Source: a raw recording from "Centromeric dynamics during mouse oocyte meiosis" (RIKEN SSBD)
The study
A collection of confocal time-lapses of mouse oocytes in meiosis, concerned with SUMO, PIAS ligases, Sgo2 and PP2A at centromeres, and with centromeric cohesion.

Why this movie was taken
It is one of several recordings of oocytes expressing mNeonGreen-PIAS1(dn)-CENP-C. PIAS1(dn) is the dominant-negative C350S form of this SUMO ligase; joining it to the centromere protein CENP-C is presumably meant to bring it to centromeres. Oocytes expressing mNeonGreen-CENP-C alone are in the same set, probably as the comparison. Left panel: fluorescence, a maximum projection of 10 planes 2.7 µm apart, with the fusion in green and H2B-mCherry (chromosomes) in magenta. Right panel: transmitted light, middle plane only. Each panel is 30 µm wide, so only part of the oocyte is seen. There are 59 frames about 15 min apart, 0 to 872.7 min; time zero is the start of the recording, and the meiotic stage then is not recorded. Jumps of the whole field are probably the microscope re-centring. Images are smoothed (gamma 0.8) with one fixed contrast per channel, so a weak channel may show mostly background. Bleaching is uncorrected, and depth is lost in the projection.
Question the movie was meant to answer (inferred from the record): how do the chromosomes behave over time in an oocyte expressing this fusion, and where and when is the green signal seen?

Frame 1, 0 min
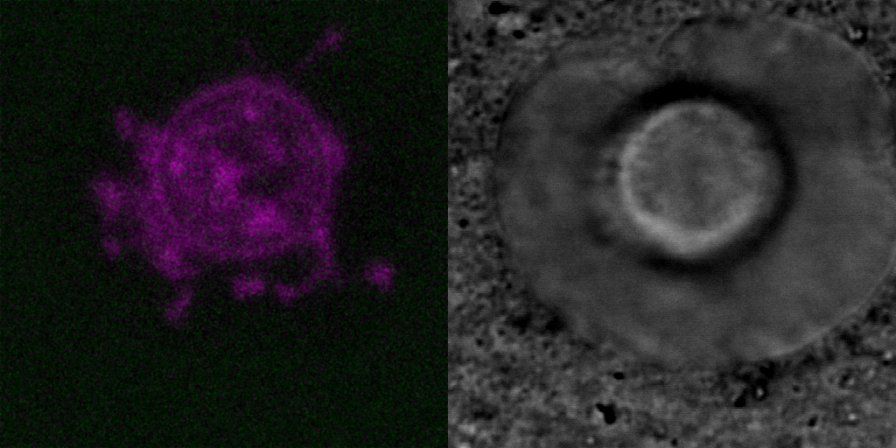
The oocyte is still in prophase I arrest: its nucleus, the germinal vesicle, is intact, with a smooth envelope separating clear nucleoplasm from granular cytoplasm and enclosing one large, round nucleolus. H2B-mCherry shows chromatin wrapped around that nucleolus as a rim, with clumps and strands reaching into the nucleoplasm. This resembles the surrounded-nucleolus arrangement, which in other work marks fully grown, largely transcriptionally silent oocytes competent to mature.

In mouse oocytes generally, cAMP signalling holds CDK1 low during arrest. Once CDK1 rises, the envelope breaks down, 20 bivalents condense and a spindle assembles around them. At anaphase I, separase cuts arm cohesin so homologues part, while Sgo2-PP2A protects centromeric cohesin and keeps sister chromatids paired until meiosis II. The fusion should carry catalytically dead PIAS1 to centromeres through CENP-C, probably to disturb local SUMOylation and test whether chromosome alignment, separation or cohesion depends on it. A defect would need comparison with CENP-C alone, since extra CENP-C could itself interfere.

No mNeonGreen foci mark the centromeres. The weak signal is instead higher in the cytoplasm than over the nucleus, so the fusion has probably been made but is largely kept out of the germinal vesicle, although autofluorescence may contribute to the cytoplasmic signal. Oocytes expressing CENP-C alone already carry about ten bright nuclear foci at this stage, so adding PIAS1(dn) seems to hinder early nuclear or centromeric loading.

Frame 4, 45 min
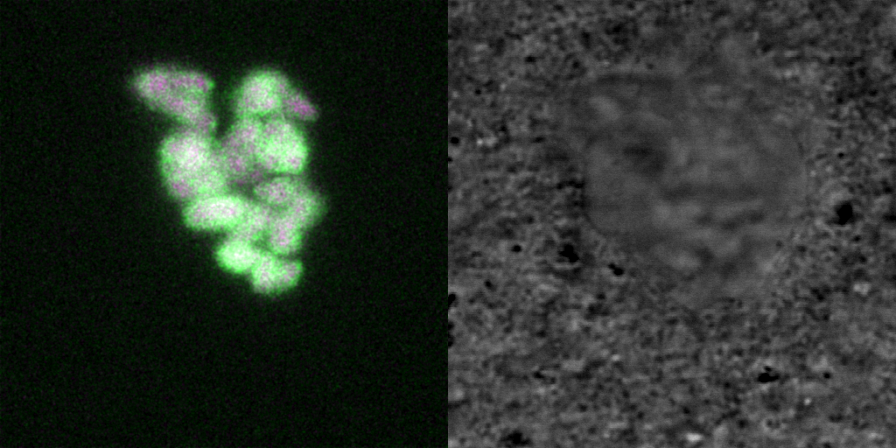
The oocyte has resumed meiosis: within the first 15 min the germinal vesicle broke down, with nucleolus and smooth envelope both gone, presumably as CDK1 activity rose. The chromatin, freed from the nucleolar surface, collapsed into a stringy tangle, then condensed through 30 min into the thick, rounded bodies seen now. These are probably bivalents, though overlap prevents counting. They lie in a granule-poor zone where a spindle is probably forming; microtubules are unlabelled and no metaphase plate exists yet.

The mNeonGreen fusion first appears on chromatin at 15 min and strengthens steadily, its ratio to H2B-mCherry rising more than threefold by 45 min. It coats whole chromosomes and often their edges rather than forming paired centromeric foci. Oocytes expressing CENP-C alone also coat their arms just after envelope breakdown, so arm binding need not come from PIAS1; excess CENP-C could be enough. What differs is that the controls also show bright centromeric foci then. Access of a cytoplasmic pool to the chromatin after breakdown best fits the timing, with continuing translation or CDK1-dependent changes in binding also possible; compaction cannot explain a rise relative to H2B.

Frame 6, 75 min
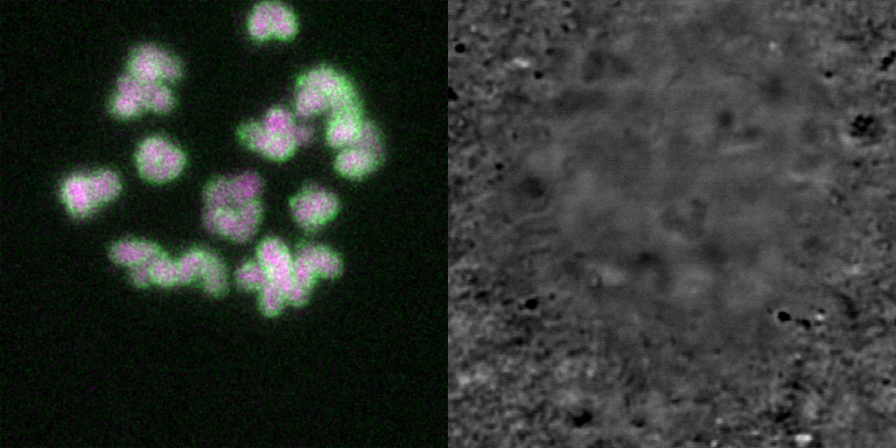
The chromosomes have scattered outward, loosening slightly by 60 min and separating mostly in the last 15 min. The packed mass about 15 µm across has become some ten bodies or groups over roughly 20 µm, most lying around the periphery with a few within. Their lobed, cross-like and bent shapes support the bivalent reading, although touching groups still prevent a count of 20.

In mouse oocytes generally, a microtubule ball grows after envelope breakdown, and chromosomes are pushed onto its surface before forming a prometaphase belt. A similar ball is probably expanding here: the granule-poor zone has widened and lost its sharp edge, as if the spindle region were excluding organelles. No plate or bipolar axis is evident, so this is early prometaphase.

The PIAS1(dn)-CENP-C fusion still outlines whole chromosomes without centromeric foci. Its signal has fallen by about a quarter relative to H2B-mCherry since 45 min, while H2B within the chromosomes is unchanged. Less overlap would dim both, so the fusion itself is being lost from chromatin, through release, degradation or bleaching.

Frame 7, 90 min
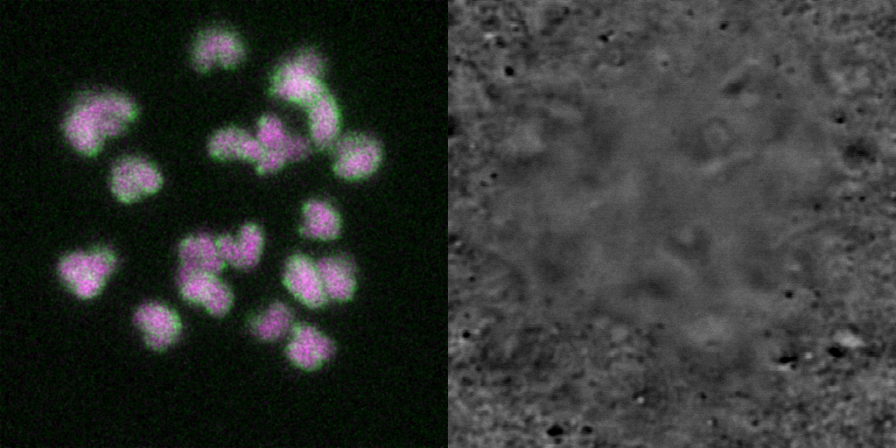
The bivalents are still individualizing rather than congressing. The chains and clusters along the lower side have broken up, giving about a dozen bodies or groups instead of ten. The whole set has widened only slightly, to roughly 22 µm, so outward spreading has slowed while neighbours separate within it. Microtubule or motor forces on chromosome arms are a likely cause, along with loss of surface stickiness, but neither is labelled. Several bodies remain inside the projected outline, as expected if chromosomes cover a ball seen from one side. The granule-poor zone persists, with no plate or bipolar axis, so early prometaphase continues.

The PIAS1(dn)-CENP-C coat has weakened further relative to H2B-mCherry. A few small spots of fusion now stand out at chromosome tips and edges, especially in the central group. Mouse centromeres lie near chromosome ends, so these may be the first centromeric enrichment, unmasked as arm-bound protein falls. They are faint and not clearly paired, so this remains tentative, and bleaching could contribute to the dimming.

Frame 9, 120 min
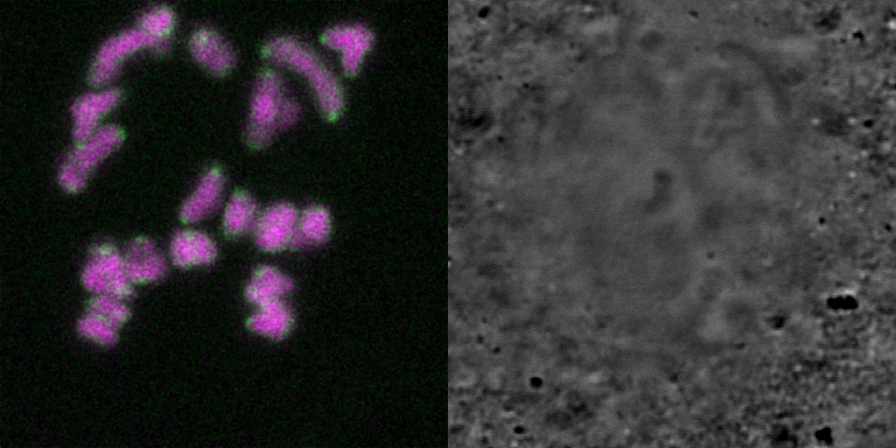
The bivalents are opening out into elongated shapes, and the fusion is becoming restricted to their ends. Curved bodies had appeared by 105 min. Now several straight or bent rods stand apart, the longest about 7 µm, and roughly 15 bodies or groups are distinguishable. The set has also begun to elongate: its longest span has grown from about 24 to 28 µm since 90 min, while its breadth has shrunk from about 22 to 19 µm. The supposed microtubule ball may therefore be starting to stretch along one axis. Early microtubule pulling on kinetochores is a likely cause of the bivalents' new shapes, though resolving arms or tilting into view could also lengthen them.

The PIAS1(dn)-CENP-C coat on the arms is much weaker, but spots persist at the tips, at both ends of the long curved bivalent and of a central rod. Homologous centromeres would lie at opposite ends of such bivalents, which strengthens the tentative centromeric reading at 90 min. Uniform bleaching would not spare the tips, so arm-bound fusion is probably being released or degraded.

The bivalents form an upper arc and a lower row around a sparse centre, with no plate or clear bipolar axis: prometaphase continues.

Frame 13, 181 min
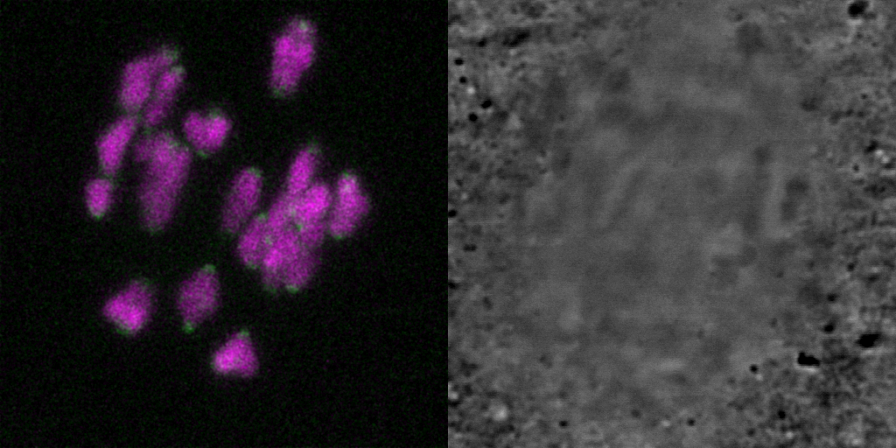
The bivalents have turned to share one long axis, which suggests that the microtubule ball is becoming a bipolar spindle. Reorientation began by 135 min and was clear by 150 min, when most rods lay nearly parallel. The granule-poor zone lengthened in the same direction, and both have since swung together, perhaps because the spindle or whole oocyte rotated.

Many bivalents carry PIAS1(dn)-CENP-C spots at opposite ends along this axis, as expected if homologous centromeres are being pulled toward opposite poles. This makes the centromeric reading firmer, although attachments are not visible. The fusion remains weak, with little left on the arms.

Spreading along the axis was widest around 150-166 min, when some chromosomes reached or crossed the field edge. At 181 min many are gathered in two loose side groups, but others lie well above and below them. Congression may be starting, but there is no metaphase plate and no sign that homologues have separated. Prometaphase continues; whether the fusion delays alignment needs the CENP-C comparison.

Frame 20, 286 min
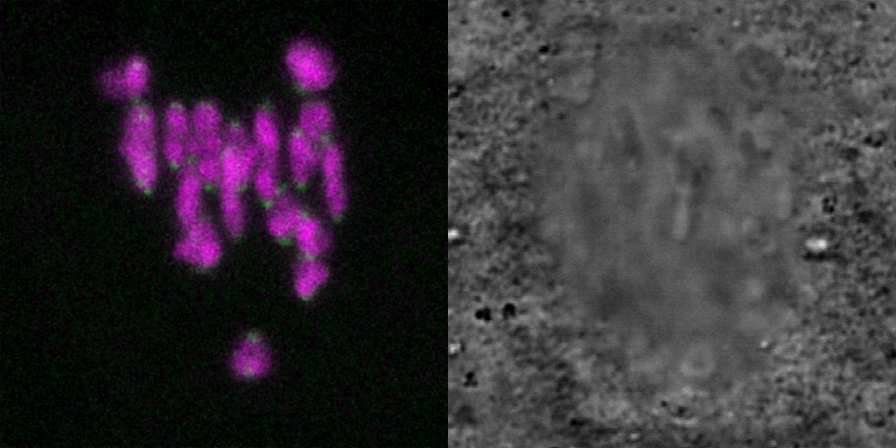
The spindle appears to be bipolar now, and the bivalents are congressing, but slowly and incompletely. Through 211 min they stayed staggered along the shared axis. By 241 min most had drawn into a group about 16 µm long, and by 286 min many form a ragged band of parallel rods, with trailing bivalents on one side. The oval granule-poor zone, elongated along the same axis, supports bipolarity, although its poles are unlabelled.

A few bivalents remain far from the band, toward both ends of the spindle region. They may lack stable attachment to both poles or be pulled mainly toward one. The gathering loosened again around 256 min, consistent with attachments still being corrected.

Weak PIAS1(dn)-CENP-C spots persist at opposite ends of many rods, so homologues still appear joined and under tension, with no anaphase. In mouse oocytes generally, stable attachment takes hours, so stragglers about 4.5 h after envelope breakdown do not alone show that the fusion impairs congression.

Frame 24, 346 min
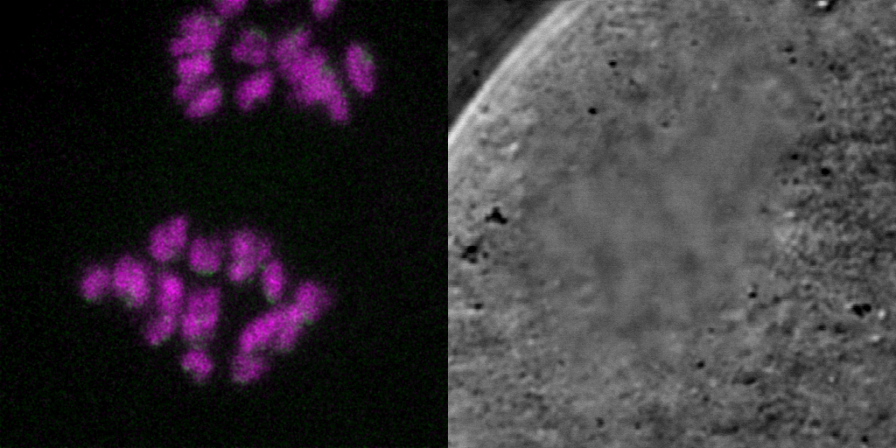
The oocyte has entered anaphase I: between 331 and 346 min its chromosomes split into two groups, now about 6 µm apart at their nearest edges. Separase has presumably cut arm cohesin after APC/C removed securin and cyclin B.

Congression had improved first. The stragglers rejoined the main set by 316-331 min, though the bivalents stayed staggered in a thick band and never formed a tight plate in these frames. Mouse oocytes generally tolerate some misalignment, but anaphase about 5.5 h after envelope breakdown is earlier than the 8 h typical in other work (PMC12436617). Two other fusion oocytes took about 5-6 and 6.5-7 h. One expressing CENP-C alone took nearly 10 h; another, already past breakdown at its first frame, took at least 6 h. Early anaphase, perhaps from a weakened spindle checkpoint, is therefore possible, but so few oocytes cannot establish it.

The separated bodies are shorter than the bivalents, as expected of dyads, but both groups are loose. Overlap and the cropped upper group prevent testing whether sisters stayed paired. PIAS1(dn)-CENP-C persists only as faint edge spots. The cortex is now nearby, perhaps through spindle migration, although re-centring complicates this.

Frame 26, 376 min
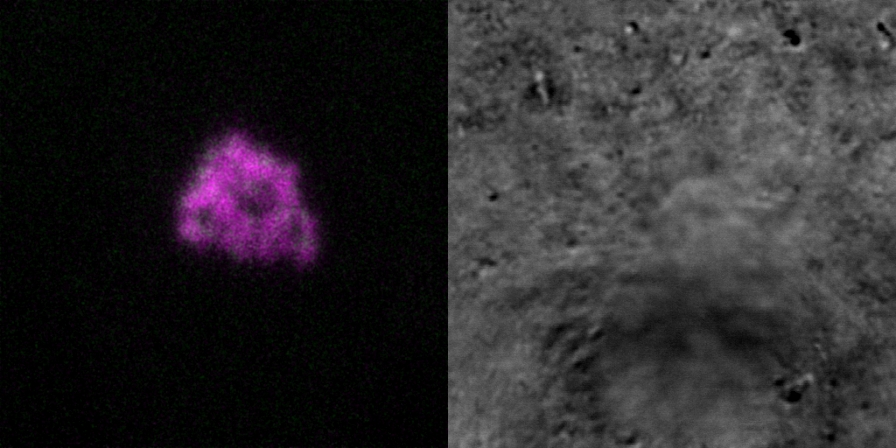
The oocyte is probably completing anaphase I and entering telophase I: the chromosomes that were loose, separate bodies at 346 min have packed into one mass about 9 µm across. At 361 min one compact body and a fainter group still trailed the main cluster; neither stands apart now, so they may have rejoined it. Falling CDK1 activity, restored chromosome surface stickiness and convergence toward a spindle pole could drive this clustering. Small gaps in the mass fit chromosomes packed around spindle microtubules, which are unlabelled.

The second set is not visible. It may lie outside the field, in a polar body, or behind this set if the spindle turned. A curved boundary has appeared beside the mass, perhaps a furrow or polar body, but extrusion is not demonstrated.

PIAS1(dn)-CENP-C now appears as diffuse patches across the chromatin rather than distinct tip spots, and its ratio to H2B-mCherry is nearly half as high again as at 346 min. Crowding would raise both signals, so the fusion is probably rebinding arms as CDK1 falls. An oocyte expressing CENP-C alone does the same at telophase I, so PIAS1(dn) is not needed for it. Sister cohesion cannot be judged.

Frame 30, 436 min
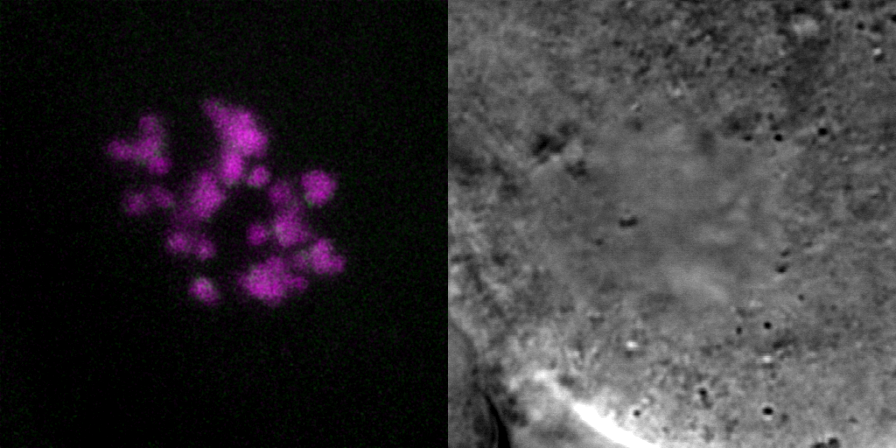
The oocyte appears to have passed from telophase I into early prometaphase II. At 391-406 min the retained chromosomes formed a compact crescent about 10 µm wide. It loosened by 421 min, then broke abruptly into about 15 bodies or groups spread over 17 µm. The chromosomes stay condensed and no nucleus re-forms, as expected when meiosis II follows without S phase. In mouse oocytes generally, CDK1 activity recovers as the second spindle assembles, so renewed microtubule forces and lost chromosome stickiness probably drive this scattering. No plate exists.

PIAS1(dn)-CENP-C bound the chromatin again for a short time. Its ratio to H2B-mCherry kept rising to a peak at 406 min, twice the anaphase value, and fell back by 436 min as the chromosomes scattered. The signal lay throughout the crescent and was brightest in spots along its convex edge, as expected if arms rebind the fusion while centromeres lead toward a pole. Low CDK1 between the divisions would explain both rise and fall. The fusion is now faint and patchy.

Several bodies are small and round, some lying in twos. They could be single chromatids from failed centromeric cohesion or dyads seen end-on, and overlap prevents a count against the expected 20 dyads. The cortex lies nearby, but no polar body is clearly identified.

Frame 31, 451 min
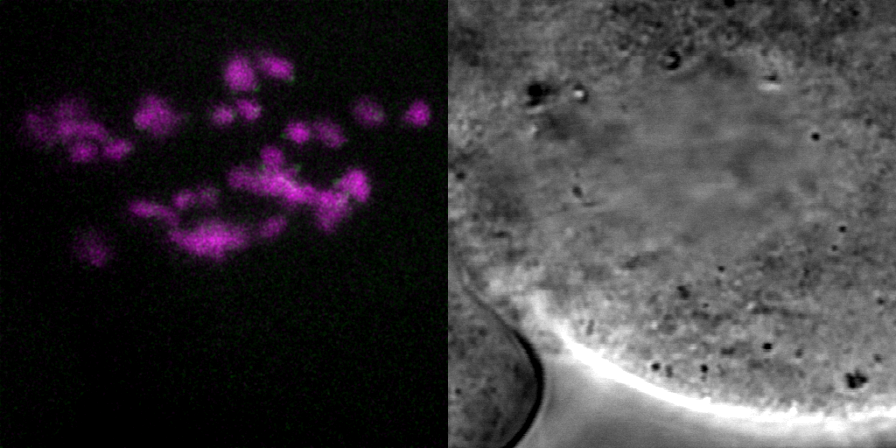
The chromosomes have spread along one axis, from about 16 to 27 µm, while their breadth stayed near 14 µm. The meiosis II spindle is probably becoming bipolar and distributing them along its length, because many bodies are elongated in that same direction and the granule-poor zone is now a clearer oval. There is no plate.

About 20 bodies or groups are now distinguishable, and several groups are clearly multiple, so the total may exceed the 20 expected dyads. Several small bodies lie in separated twos, about 2 µm apart. This strengthens the case for lost centromeric cohesion, since single chromatids cannot biorient and would scatter along a spindle. However, widely splayed dyad arms could be counted twice, and normal prometaphase II also scatters chromosomes.

PIAS1(dn)-CENP-C appears as a few tiny edge spots, plausibly centromeric. A rounded granular body against the cortex could be the first polar body, but it is cropped and shows no H2B signal, so a neighbouring oocyte is possible.

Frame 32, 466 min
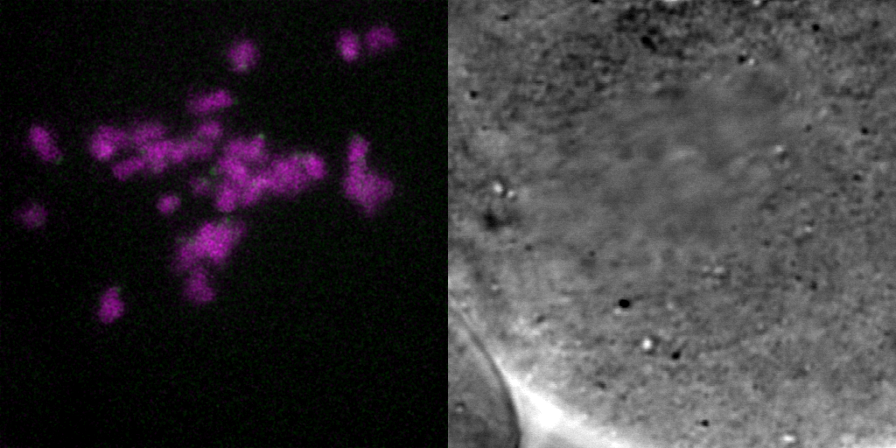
The oocyte remains in prometaphase II, and its chromosomes are being rearranged rather than aligned. Many have drawn into a loose, irregular band about 16 µm long, while isolated bodies and small groups lie on nearly every side. The whole set is still about 27 µm long and only 15-16 µm broad, so it remains drawn out along one axis, which has tilted slightly since 451 min. That suits an elongated spindle that has turned a little. The band could be early congression or chromosomes strung along the spindle; without labelled microtubules these cannot be separated.

Several outliers are small, single bodies, and two lie about 2 µm apart far from the band. Single chromatids lacking stable biorientation would behave this way, but so would intact dyads with unstable attachments, and overlap still prevents a count. Premature loss of sister cohesion therefore remains plausible but unproven.

PIAS1(dn)-CENP-C persists as a few tiny spots at chromosome edges, too weak to show paired sister centromeres.

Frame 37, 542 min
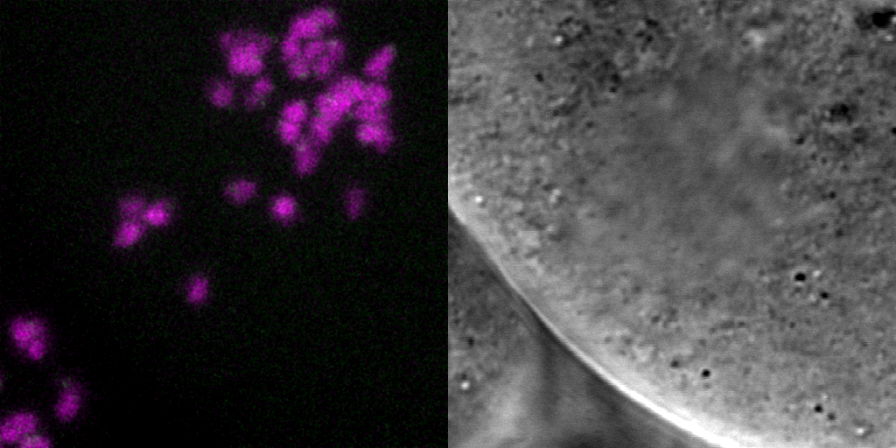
The oocyte remains in prometaphase II and has still not built a metaphase plate. Its chromosomes gathered into a set about 20 by 14 µm by 497 min and were most crowded at 512 min. By 542 min they had redistributed into loose clusters on the side away from the cortex, with single bodies and a trio left up to about 15 µm behind. These unequal groups do not look like anaphase II. Repeated gathering and loss of order suggests unstable attachment. Single chromatids from failed centromeric cohesion would explain it, but so would intact dyads with faulty kinetochores, and clusters still prevent a count.

A condensed, H2B-positive body lay inside the adjoining granular body at 482 min, and several are visible beyond the oocyte's cortex now. That settles much of the 451 min doubt: the body is probably the first polar body, holding the other anaphase I set, although projection leaves some uncertainty.

PIAS1(dn)-CENP-C still marks chromosome edges as tiny spots, about as bright as at 436 min. Its diffuse signal on the chromatin continues to fade, through loss of fusion, bleaching or both.

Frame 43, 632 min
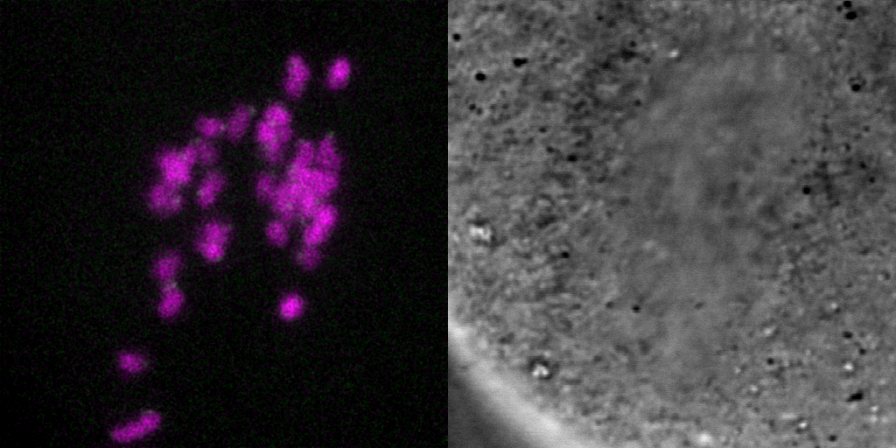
The oocyte is still in prometaphase II, and another attempt to gather its chromosomes has failed. By 572 min most were packed into an irregular band about 14 µm long, with six or seven small bodies left on its cortical side. From 587 min the band broke up, and by 617 min chromosomes were strung around the spindle region. Now they form two loose side groups with singles at both ends, spanning about 30 µm.

The granule-poor zone remains a clear oval, elongated roughly as the chromosomes are, so a spindle probably persists and complete spindle collapse is less likely. Unstable attachment fits better. About 20 bodies or groups are distinguishable and the largest clump is clearly multiple, which again hints at more than 20 units. Single chromatids from lost centromeric cohesion would gather and scatter this way, but dyads with faulty kinetochores could too.

PIAS1(dn)-CENP-C remains in tiny edge spots on faint chromatin, too weak to show whether sister centromeres are paired. The chromosomes in the probable polar body stayed separate until they left the field.

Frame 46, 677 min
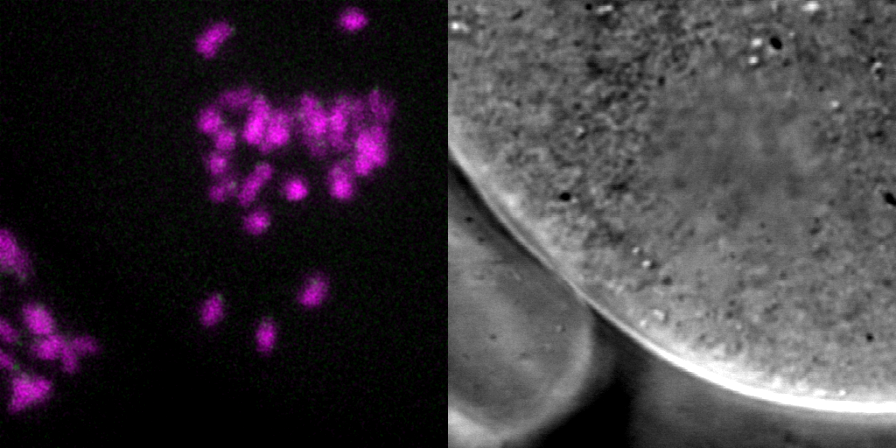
The oocyte stays in prometaphase II, but it has again drawn most of its chromosomes together. By 647 min the two side groups had joined into an irregular band with singles on both sides. The band loosened and tilted at 662 min, then by 677 min became a crowded strip about 13 µm long, fringed by small bodies on its cortical side. Two bodies lie beyond one side and three beyond the other, the latter near the cortex. This looks like partial congression across a bipolar spindle with stragglers toward both poles; their small, unequal numbers argue against anaphase II.

Four of the five free bodies measured carry only about half to two-thirds of one-twentieth of the set's H2B signal, the share expected of an average dyad, whereas free bivalents in meiosis I carried about a full twentieth. Single chromatids held by one pole would fit both size and behaviour. Dyads of the smallest chromosomes, depth blur and unstable attachments could mimic this, and overlap still blocks a count.

The adjoining body, back in view, is clearly separated from the oocyte by a cleft and contains H2B-positive chromosomes, strengthening its identification as the first polar body. Its chromosomes remain condensed. PIAS1(dn)-CENP-C persists as tiny spots.

